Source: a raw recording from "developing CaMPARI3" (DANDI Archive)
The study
CaMPARI is a fluorescent calcium sensor that violet light converts permanently from green to red while calcium is high. Its fluorescence also dims reversibly on binding calcium, opposite in sign to GCaMP. The authors expressed CaMPARI1 and candidate variants in mice with viral vectors and compared them by two-photon imaging of visual cortex.

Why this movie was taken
It is one of many recordings in that comparison, not chosen for what it shows, and may be uneventful. Mouse AAV CaMPARI 1 C5 (P60) expresses CaMPARI1 from locally injected AAV; primary visual cortex, 130 µm deep by the recording's name, 950 nm excitation. Stimuli and any violet light are not stated. Left: fluorescence, fixed contrast. Right: same area, dimming below each pixel's 85th percentile in this clip, in noise units (1 black, 10 white); a calcium rise should look white. Clip 0 to 29.8 s, 150 frames, 0.2 s apart, each averaging 6 raw frames (30 Hz); central 320x492 px, smoothed in time and space, more in the right panel. Scale not recorded. Excerpt placed using the authors' traces, not at random. Motion and bleaching are uncorrected; noise mottle, movement, bleaching, stray light or vessel shadows can also appear.

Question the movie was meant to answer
Does CaMPARI1 fluorescence change over time in this field, where and when, and can any change be told from noise, movement or bleaching?

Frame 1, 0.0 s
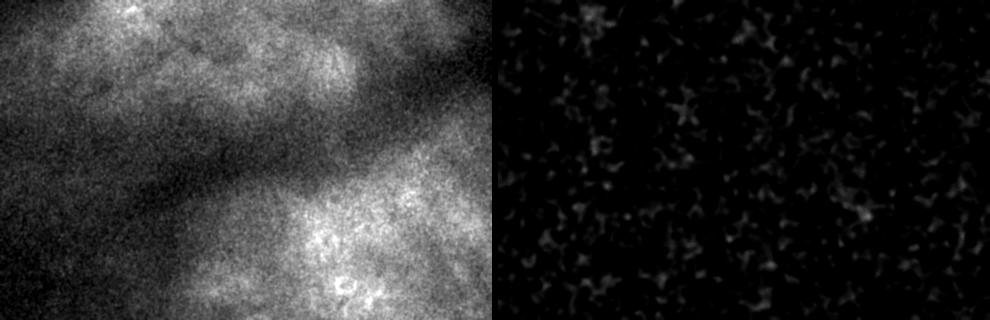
The tissue is the upper part of mouse primary visual cortex, probably near the layer 1 to layer 2/3 border at 130 µm, where neuronal cell bodies sit in neuropil, a felt of dendrites, axons and synapses. When a neuron fires, voltage-gated channels admit calcium. Calcium binds CaMPARI1's calmodulin, which then grips its partner peptide and dims the green chromophore until pumps and exchangers clear the ion. An active neuron should therefore darken briefly and recover, while synchronous input could dim the neuropil over a wider area. With no violet light stated, this reversible dimming is the response to look for.

At the start, the neuropil supplies most of the fluorescence, as a haze with few resolvable somata. One small ring with a dark centre in the brightest patch fits a neuron with the sensor in its cytoplasm and little in its nucleus. The dark oblique band between two labelled territories is probably the shadow of an overlying blood vessel, though uneven viral expression may add to it. The dimming map holds only faint scattered mottle. Its slightly stronger spot in the neuropil below the band is too weak and irregular to call a cell, so the network shows no clear calcium rise yet.

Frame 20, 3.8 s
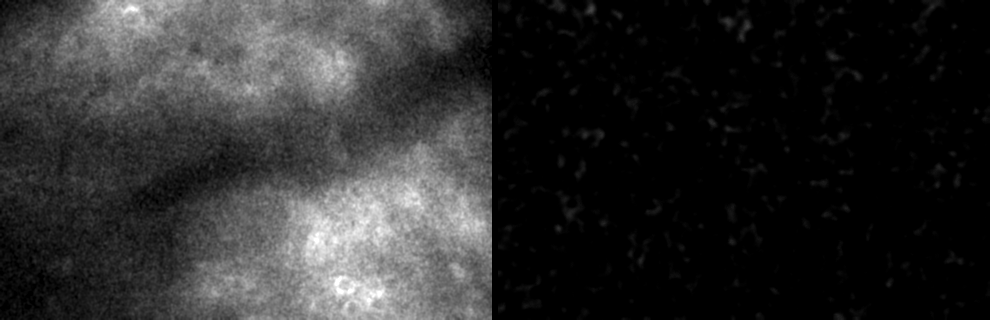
The cortex shows no neuron with a convincing calcium transient, but its overall fluorescence is not steady. It brightens by about 3% from the start to a peak near 2.8 s, then loses about 2% by 3.8 s. The ring-shaped soma rises and falls with its surroundings, within the noise, so its cytoplasmic CaMPARI1 reports no large calcium rise of its own. A quiet cell, or one firing too few spikes to dim the sensor above noise, would look the same.

The stronger spot in the neuropil below the dark band is gone by 0.6 s, which supports reading it as noise. A weak patch of dimming beside the labelled soma at the opposite edge fades between 0.6 and 2.0 s, too weakly to call local activity.

The faint mottle thins across the whole field by 2.0 to 2.6 s and partly returns by 3.8 s because of this slow swing. It is too large and smooth to be random noise. Since it includes the poorly labelled shadow in nearly the same proportion, a change in brightness or blood volume explains it at least as well as shared calcium leaving and re-entering the neuropil.

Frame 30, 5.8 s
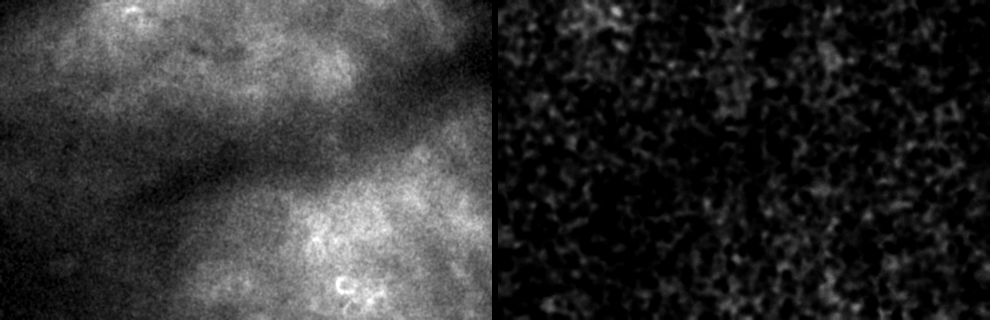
The labelled neuropil continues to dim as a population, and the loss now becomes steep. Fluorescence has been falling slowly since about 3 s and is about 5% below its 2.8 s peak by 5.4 s; another 2% goes in the next 0.4 s. Faint dimming appears in the map from about 4.2 s, denser in the brightly labelled territory below the vessel shadow and around the labelled soma at the opposite edge. Synchronous synaptic input could produce this, by raising calcium in many dendrites and axons together so that CaMPARI1 dims across the felt.

The evidence does not favour calcium yet. Noise units exaggerate dimming where label is strong, whereas in proportion the shadow loses nearly as much light as the bright tissue by 5.8 s. That is what a drop in excitation, or blood absorbing more light, would do, although light from labelled tissue out of focus also reaches the shadow. The ring-shaped soma looks more like an open C, but its position is steady. Neither soma stands out as a separately dimming cell. Recovery would argue against bleaching, but would not by itself identify calcium.

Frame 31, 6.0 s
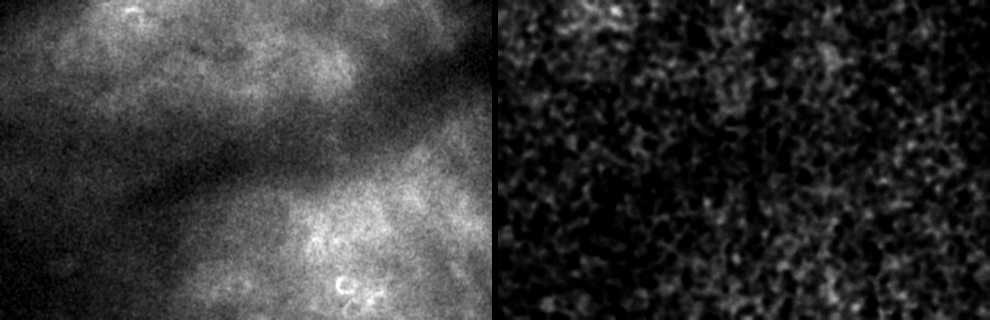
The shared dimming of the neuropil enters its fastest phase, so if calcium is the cause, it is entering the felt of dendrites and axons much faster than it is cleared. The field loses a further 1.6% of its fluorescence in 0.2 s, to nearly 9% below the 2.8 s peak. The dimming map looks denser in the bright territory below the vessel shadow and around the labelled soma at the opposite edge, but the shadow loses almost as large a fraction. Many of the same small patches persist from 5.8 s, though temporal smoothing shares signal between these frames.

The ring-shaped soma and its small neighbour keep their positions and are at least as distinct as before, which weakens the case for drift or defocus. A short streak of dimming lies along one side of the ring-shaped soma, whereas calcium filling its cytoplasm should dim the whole ring. Noise or a neighbouring process is therefore more likely than firing of that cell. Synchronous synaptic input remains possible, but so does a change in brightness or blood volume, and with no recovery yet, bleaching cannot be excluded.

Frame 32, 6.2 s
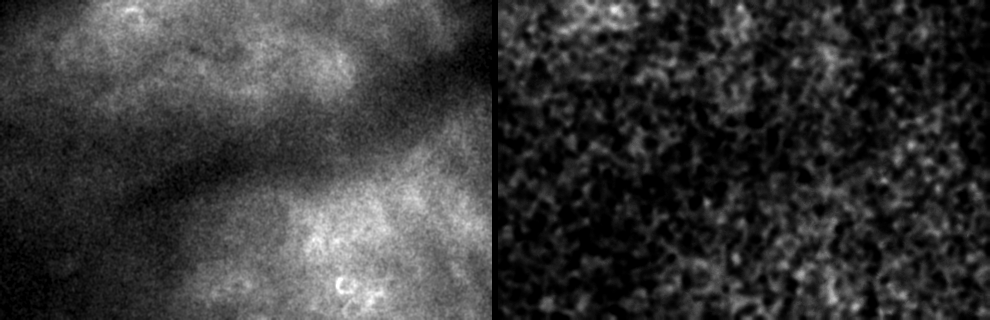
The neuropil keeps dimming, so if calcium is the cause, it is still entering dendrites and axons faster than pumps and exchangers remove it. Fluorescence is now about 10% below its 2.8 s peak, and half of that loss came in the last 0.8 s after a slower slide. The dimming fills in between existing patches and travels nowhere as a wave. It looks strongest in the bright territory below the vessel shadow and around the labelled soma at the opposite edge, but the bright territory, the shadow and the poorly labelled tissue lose similar fractions, about 8 to 10%.

The ring-shaped soma and its neighbour hold their outlines, which argues against a large shift of the tissue. Neither cell dims more than its surroundings. Summed synaptic input could build up like this. However, an equal fractional loss where label is rich and poor is expected of anything that scales light over the whole field, such as dilating vessels absorbing more of it or a drop in laser power. In mouse visual cortex, calcium-insensitive GFP also dims during visual stimulation, to the same degree in weakly and strongly labelled cells [PMC12119086].

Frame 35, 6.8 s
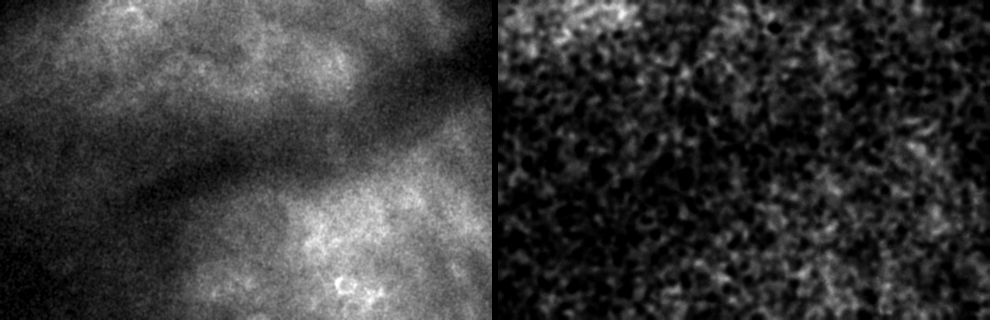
The shared dimming turns near 6.4 s, at about 10.6% below the 2.8 s peak, and has eased only slightly by 6.8 s. If calcium caused it, pumps and exchangers would now be removing it faster than it enters, letting CaMPARI1 release calcium and brighten. This first partial recovery argues against bleaching as the sole cause, but a passing brightness or blood-volume change would also reverse.

The tissue around the labelled soma at the opposite edge does the reverse, gaining dimming to become the strongest area. It includes the poorly labelled corner beyond that soma, which has lost about 17% against 10% elsewhere. Local activity is possible, but dimming that covers soma and poorly labelled tissue together suits a regional cause better than one firing cell; a dilating vessel overhead is a guess. Fine texture keeps its sharpness in both labelled territories, so a general focus change is unlikely. A compact patch also stands out in the neuropil near the shadow's border. The ring-shaped soma still shows no dimming of its own that fills its cytoplasm.

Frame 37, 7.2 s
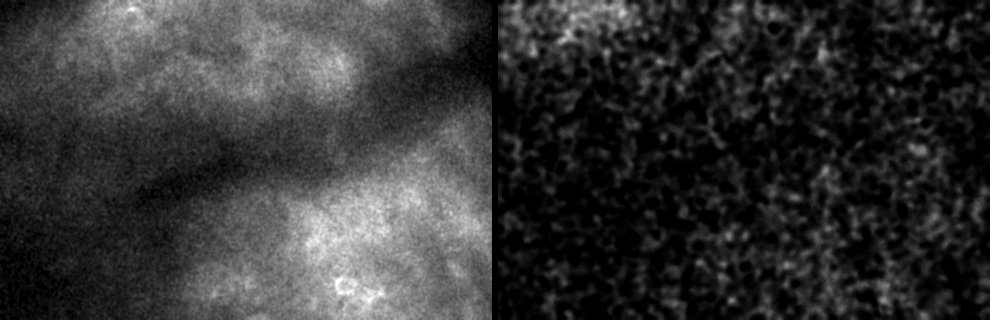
The neuropil continues to recover, with the shared dimming falling at each step to 7.2 s. If calcium caused the dimming, clearance now clearly outpaces entry and CaMPARI1 is returning to its bright, calcium-free state. The dimming map thins quickly, but the fluorescence itself has regained only about 2 of the 10.6% it lost. Reversal across both labelled territories makes bleaching a poor explanation for the episode. A steep fall over about 1 s and a slower return could fit a calcium signal, as could a passing brightness or blood-volume change, and the shadow recovers in step.

The tissue around the labelled soma at the opposite edge weakens too, although it remains the strongest area. One compact patch near the shadow's border outlasts its surroundings. It lies on a small, faint rounded profile, probably a soma, that looks about 5% dimmer relative to its surroundings. That makes it a weak candidate for a firing cell, because fluctuations of this size are common in the neuropil. The ring-shaped soma looks more completely closed and does not dim separately.

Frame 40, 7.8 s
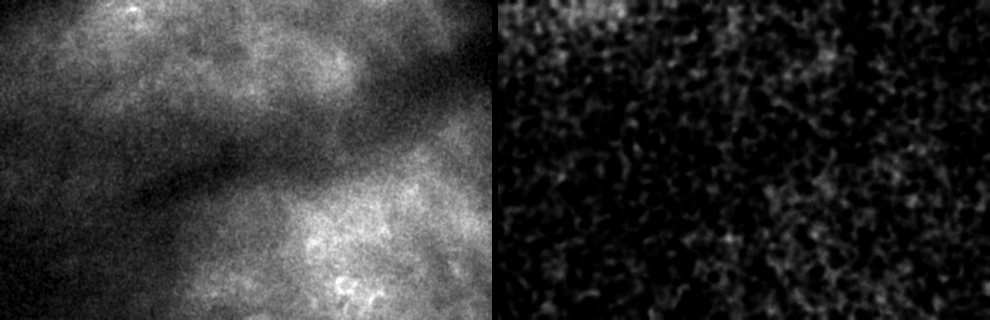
The neuropil is only part-way back, as would be expected if pumps and exchangers were still clearing calcium and CaMPARI1, known for slow calcium unbinding [PMC6202339], were returning gradually to its bright form. The return slows after about 7.4 s, and the field is still about 7% below its 2.8 s peak, roughly 2% below where it stood just before the steep fall. The remaining dimming shows in the bright territory below the vessel shadow, while the shadow lags by a similar fraction.

The tissue around the labelled soma at the opposite edge fades steadily too but stays the most dimmed. The compact patch on the rounded profile near the shadow's border has nearly faded, so it gives no sign of sustained firing. The ring-shaped soma opens toward a C again without separate dimming. Its outline does not track the shared dimming, which weakens focus change as an explanation. A passing brightness or blood-volume change remains possible.

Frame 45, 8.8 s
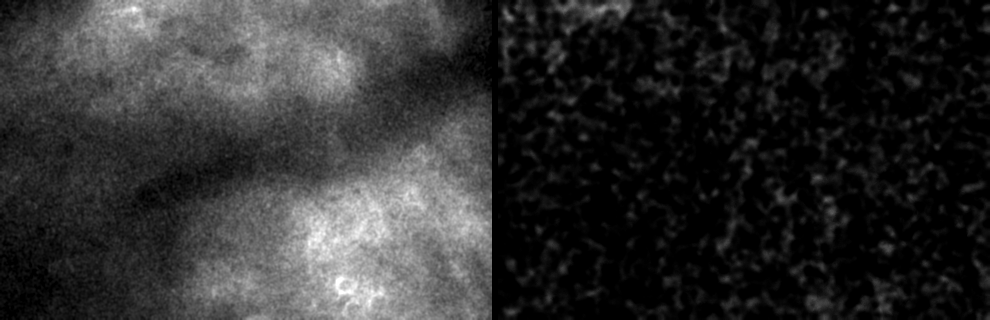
The neuropil keeps recovering: the remainder in the bright territory below the vessel shadow thins steadily, leaving only sparse mottle by 8.8 s. The recovery is not complete, since the field is still nearly 6% below its 2.8 s peak and continues to brighten. If calcium caused the episode, dendrites and axons are approaching rest and CaMPARI1 is losing its calcium. The return has now taken about 2.4 s, slower than the steep fall of about 1 s that preceded it. A shared calcium signal could have this shape, but so could a passing brightness or blood-volume change. The continued return argues against bleaching as the main cause.

The tissue beside the labelled soma at the opposite edge keeps a narrow strip of dimming. The poorly labelled corner beyond that soma also lags, still about 10% down, so this is a regional lag more than a calcium-filled cell. The ring-shaped soma fluctuates slightly near 8.2 s without dimming as a whole, so it shows no sign of firing.

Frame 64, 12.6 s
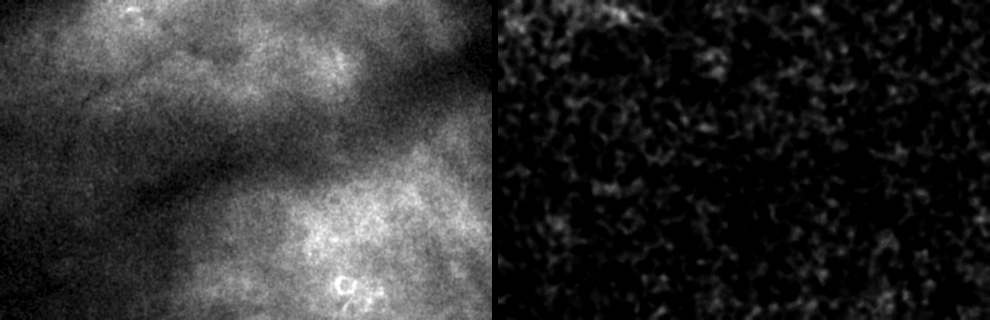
The neuropil brightens to a quiet point near 10.0 s, about 3.6 s after the trough, though the field remains nearly 4% below its 2.8 s peak. Slow calcium clearance from dendrites and axons, with CaMPARI1 releasing calcium, could give a steep fall and a slower return. A passing brightness or blood-volume change still could too.

Weak dimming returns across the field by 11.4 s, a loss of about 2.5%, then becomes uneven. By 12.6 s it concentrates around the labelled soma at the opposite edge and in a compact patch in that same territory, first visible at 12.0 s, while much of the bright territory below the shadow stays quiet. The edge soma and the poorly labelled corner beyond it fall together, about 4% more than the field as a whole. Local calcium entry could contribute, but a shared fall that includes tissue with little label points to something regional, perhaps a vessel overhead. No soma is resolved at the patch. The ring-shaped soma stays bright, with no sign of firing.

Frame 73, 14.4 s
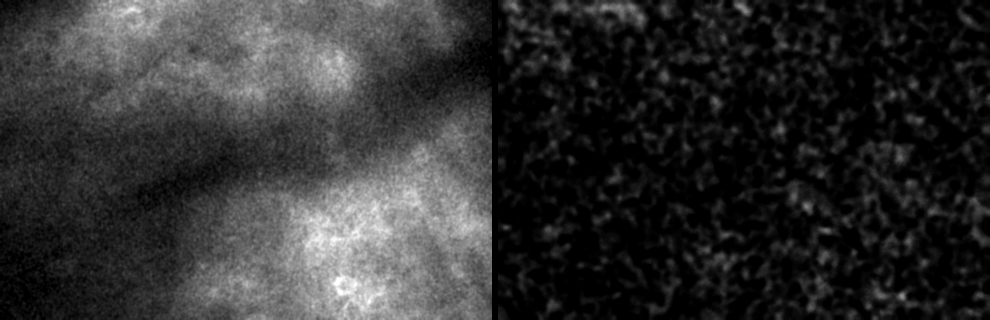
The cortex shows only weak, uneven dimming, with no neuron showing a convincing calcium transient. The compact patch in the edge soma's territory is largely lost by 13.2 s. The dimming around the edge soma wavers but does not clear: soma and poorly labelled corner are both still about 3 to 4% dimmer than the rest of the field would predict at 14.4 s. Because they move together, a regional cause remains likelier than firing of that cell.

A brief thickening of mottle at 13.2 s includes the poorly labelled shadow, so it suggests a dip in brightness or blood volume more than synaptic calcium. By 14.4 s, small patches appear in the neuropil below the shadow, near its border. Renewed input to local dendrites and axons could start this way, but the patches are barely above the mottle. The ring-shaped soma stays bright. Its dark centre looks less distinct at 14.4 s, but equally small areas of neuropil fluctuate as much, so this needs no change in the cell or the focus. Whether the dimming grows across the neuropil will help separate these.

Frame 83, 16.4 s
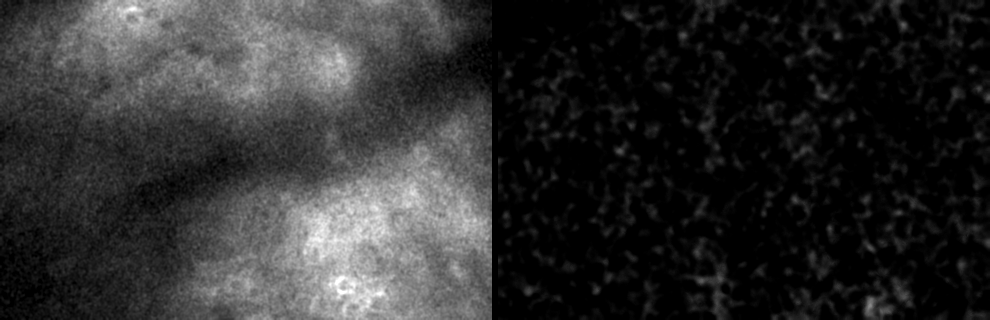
The input that might have been starting in the neuropil below the vessel shadow does not spread, and the field brightens slightly by 16.4 s. One small patch near the shadow's border stays faintly dimmed from 14.4 to about 15.8 s, then fades. A brief calcium rise in a few dendrites or axons could do this, but the patch has no cell shape and barely exceeds the noise.

The clearest change is at the opposite edge. Dimming around the edge soma clears mostly between 15.4 and 16.4 s, and the poorly labelled corner beyond it goes on to brighten well above its usual level. Calcium clearance can only restore the bright form of CaMPARI1, so an overshoot in tissue with little label suggests a vascular or optical change, perhaps a vessel narrowing.

A compact patch beside the ring-shaped soma, at or next to its small neighbour, gathers from about 14.8 s and outlasts the surrounding mottle to 16.4 s. Local calcium entry is possible, but the neighbour does not dim beyond its ordinary fluctuation. The ring-shaped soma itself is still bright and gives no clear sign of firing.

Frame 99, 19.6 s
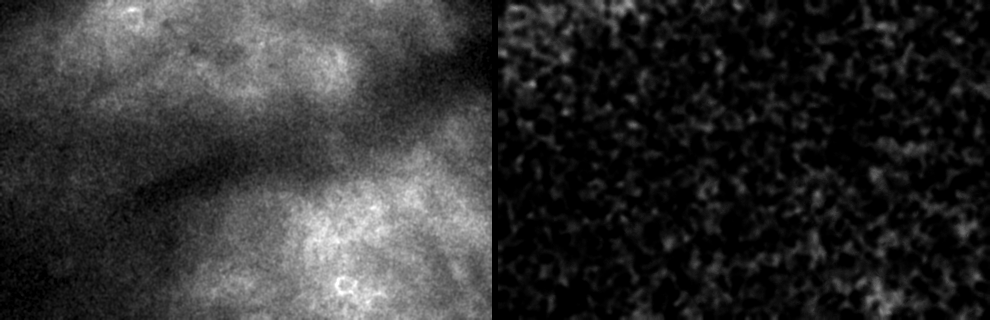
The ring-shaped soma shows the clearest single-neuron calcium signal so far. Its whole cytoplasmic ring begins to dim from about 16.4 s, reaches its lowest near 17.2 s and recovers more slowly, half-way by about 18.2 s with a small remainder at 19.0 s. The ring loses about 8% of its light, or over a third of its excess over the nearby neuropil. All sides dim, by 5 to 10%, and the centre darkens too, as expected when calcium fills the cell body. Its outline stays in place while its bright neighbours hold their sharpness, which argues against movement or refocusing. A short burst of spikes opening calcium channels would give this fast fall and slow return, since CaMPARI1 releases calcium slowly [PMC6202339]. Visual responses of CaMPARI1 neurons in this area are of similar size, about 10% [PMC9871923]. What drove the cell is not shown.

Other changes are less specific. The poorly labelled corner beyond the edge soma is brightest near 17.0 s, then falls back, so it reports no calcium rise. From about 19.0 to 19.6 s a second shared dimming begins in both territories and across the shadow. Synchronous synaptic input could start this way, as could a change in brightness or blood volume.

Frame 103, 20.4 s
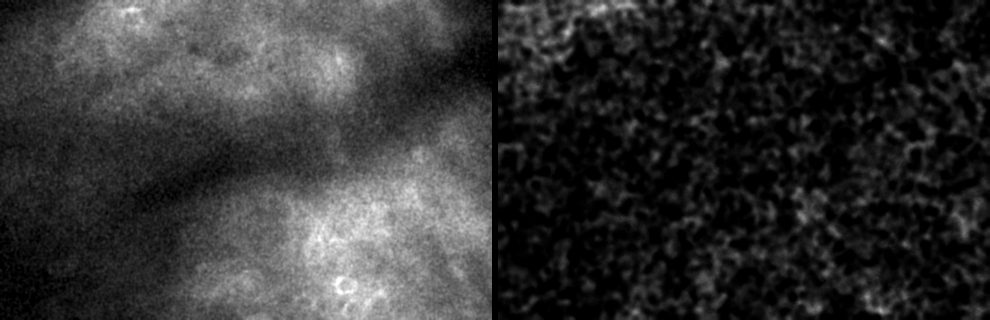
The shared dimming of the neuropil broadens, as it would if synaptic input were raising calcium in many dendrites and axons and CaMPARI1 were dimming across the felt. It deepens mostly between 19.6 and 20.0 s, to about 4% below the level at 18.8 s, then roughly holds to 20.4 s. However, the poorly labelled shadow loses nearly the same fraction, so a brightness or blood-volume change fits at least as well as calcium.

The strongest local dimming lies around the edge soma and the poorly labelled corner beyond it, which has lost about 7%. Because tissue with little label takes part, this is more likely vascular or optical than firing of that soma. At the shadow's border, a patch narrows into a hook around tissue that is not dimmed, with no cell outline, and a patch beside the ring-shaped soma shrinks by 20.4 s; both are close to the usual mottle. The ring-shaped soma is back to its usual contrast with the neuropil by about 20 s, completing its recovery from the transient near 17 s, and does not dim on its own again here.

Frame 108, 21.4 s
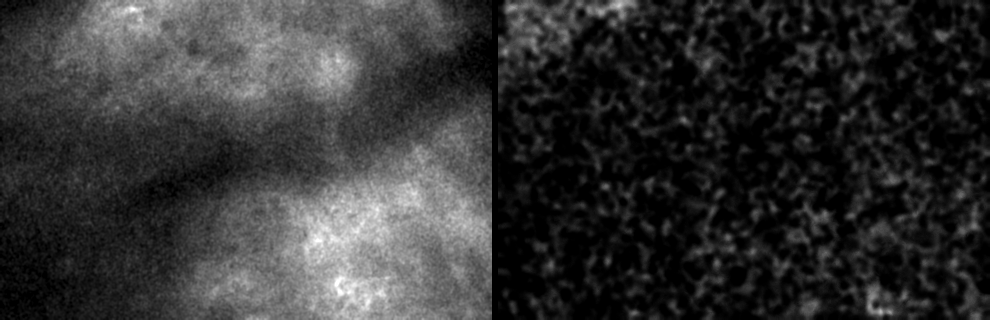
The neuropil's shared dimming neither builds nor clears through 21.4 s. If calcium is the cause, entry into dendrites and axons now roughly balances removal by pumps and exchangers, so CaMPARI1 stays partly dimmed. The plateau is equally flat over the poorly labelled shadow, so a lasting brightness or blood-volume drop fits at least as well.

The dark centre of the ring-shaped soma fills in by 21.4 s and a faint strand bridging the shadow becomes easier to see. A neuron's nucleus would not fill with sensor this fast, and equally small areas of neuropil fluctuate as much, so noise may be enough. Fine texture below the shadow softens by only a few percent, which leaves room for at most a small focus change. Dimming strengthens at or beside the small neighbour from 20.6 s, as an angular patch, but that cell is barely dimmer than its usual range, so calcium entry there is unproven. The dimming around the edge soma persists and the corner beyond it reaches its lowest level of this episode, near 21 s. The hook near the shadow's border breaks up by 21.0 s, so it gives no sign of sustained local activity.

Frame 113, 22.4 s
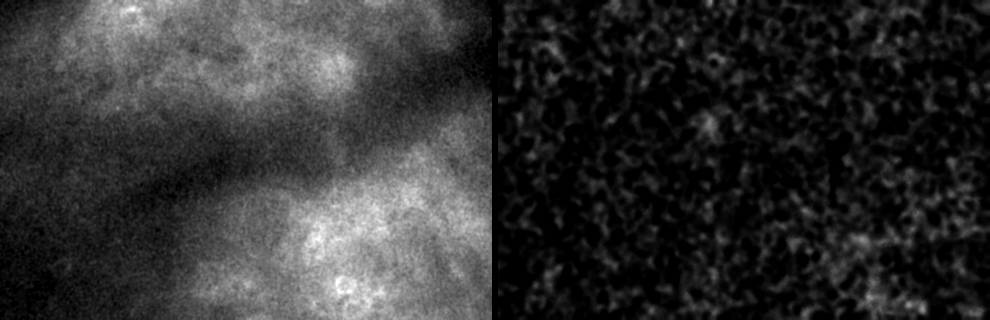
The shared dimming now breaks up by region: the tissue beside the edge soma recovers while the bright territory below the vessel shadow stays dimmed, with some patches dimming further. From 21.4 to 22.4 s the edge soma regains about 3% and the poorly labelled corner beyond it about 7%, whereas the bright territory changes by almost nothing. If calcium is the cause, dendrites and axons near the edge soma are clearing it while input continues elsewhere. One uniform brightness change cannot explain this difference alone.

The fastest recovery is in tissue with little label, however, so a local vessel narrowing again could explain it as well as, or better than, calcium clearance. The ring-shaped soma again looks like a crisp ring by 22.4 s, without a dip of its own. Dimming beside the small neighbour becomes less angular and spreads into nearby neuropil, without filling either cell. A faint compact patch appears from about 22.0 s at the shadow's opposite border, but no soma is resolved there, so local calcium entry remains a guess.

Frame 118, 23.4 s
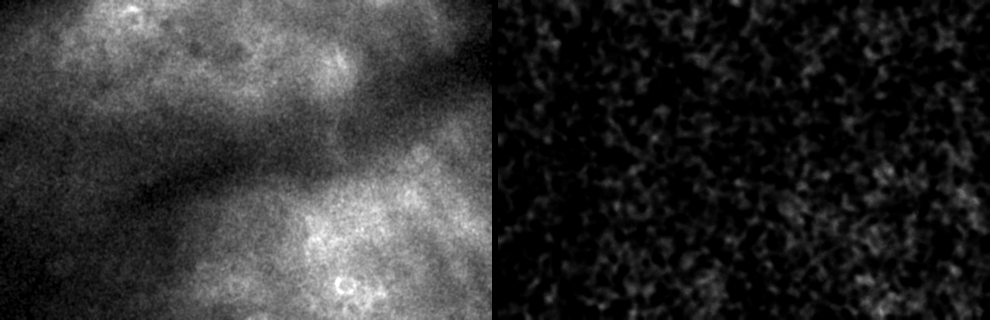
The neuropil continues an uneven return toward rest, as it would if dendrites and axons were clearing residual calcium and CaMPARI1 were brightening again. The strongest dimming between the shadow and the ring-shaped soma weakens and breaks up through 23.4 s, and dimming beside the small neighbour shrinks to a faint patch. The compact patch at the shadow's opposite border largely disappears by 23.0 s without revealing a soma, so it remains a weak candidate for local calcium entry.

Recovery is not uniform: a small patch on the bright side of the shadow's border gathers from about 22.8 s and persists to 23.4 s. Local input is possible, but a small rounded profile nearby and the strand bridging the shadow become clearer meanwhile, so slight refocusing is at least as likely. The ring-shaped soma stays closed and bright, with no whole-cell dimming, so it gives no sign of firing, and a stable ring argues against a large shift.

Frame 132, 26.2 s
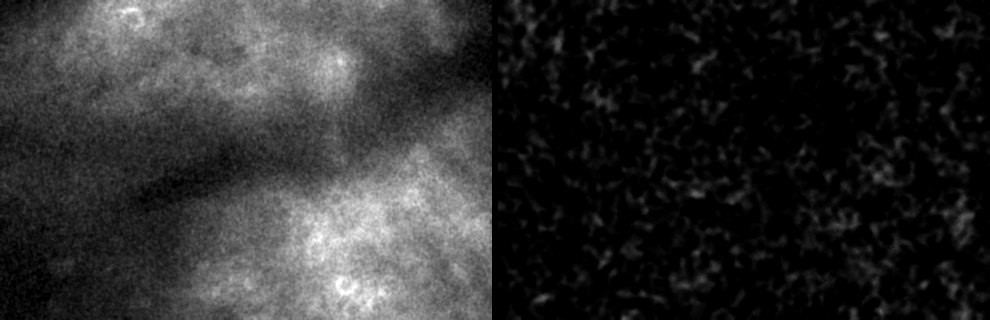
The neuropil partly recovers, as expected if pumps and exchangers were returning dendrites and axons toward resting calcium and CaMPARI1 were brightening. The shared dimming holds at 23.8 s, thins sharply by 24.4 s and is sparse by 24.8 s. This second episode lasted about 6 s from 18.8 s. Such slow swings suit prolonged shared input better than one burst, but slow vessel-diameter changes, common in cortex, could also cause them. The return this late in the clip argues against substantial bleaching.

The poorly labelled corner beyond the edge soma overshoots again, peaking near 24.6 s about 9% above its usual level and then falling back. Resting calcium cannot explain such brightening where label is sparse, which supports a vascular or optical influence there. Faint dimming thickens across the field near 25.8 s, then thins by 26.2 s. The patch on the bright side of the shadow's border weakens and reappears in nearly the same place, and another persists at that territory's outer margin from 24.8 s. Local input is possible, but neither outlines a cell. The ring-shaped soma varies only within its usual range, so it gives no sign of firing here.

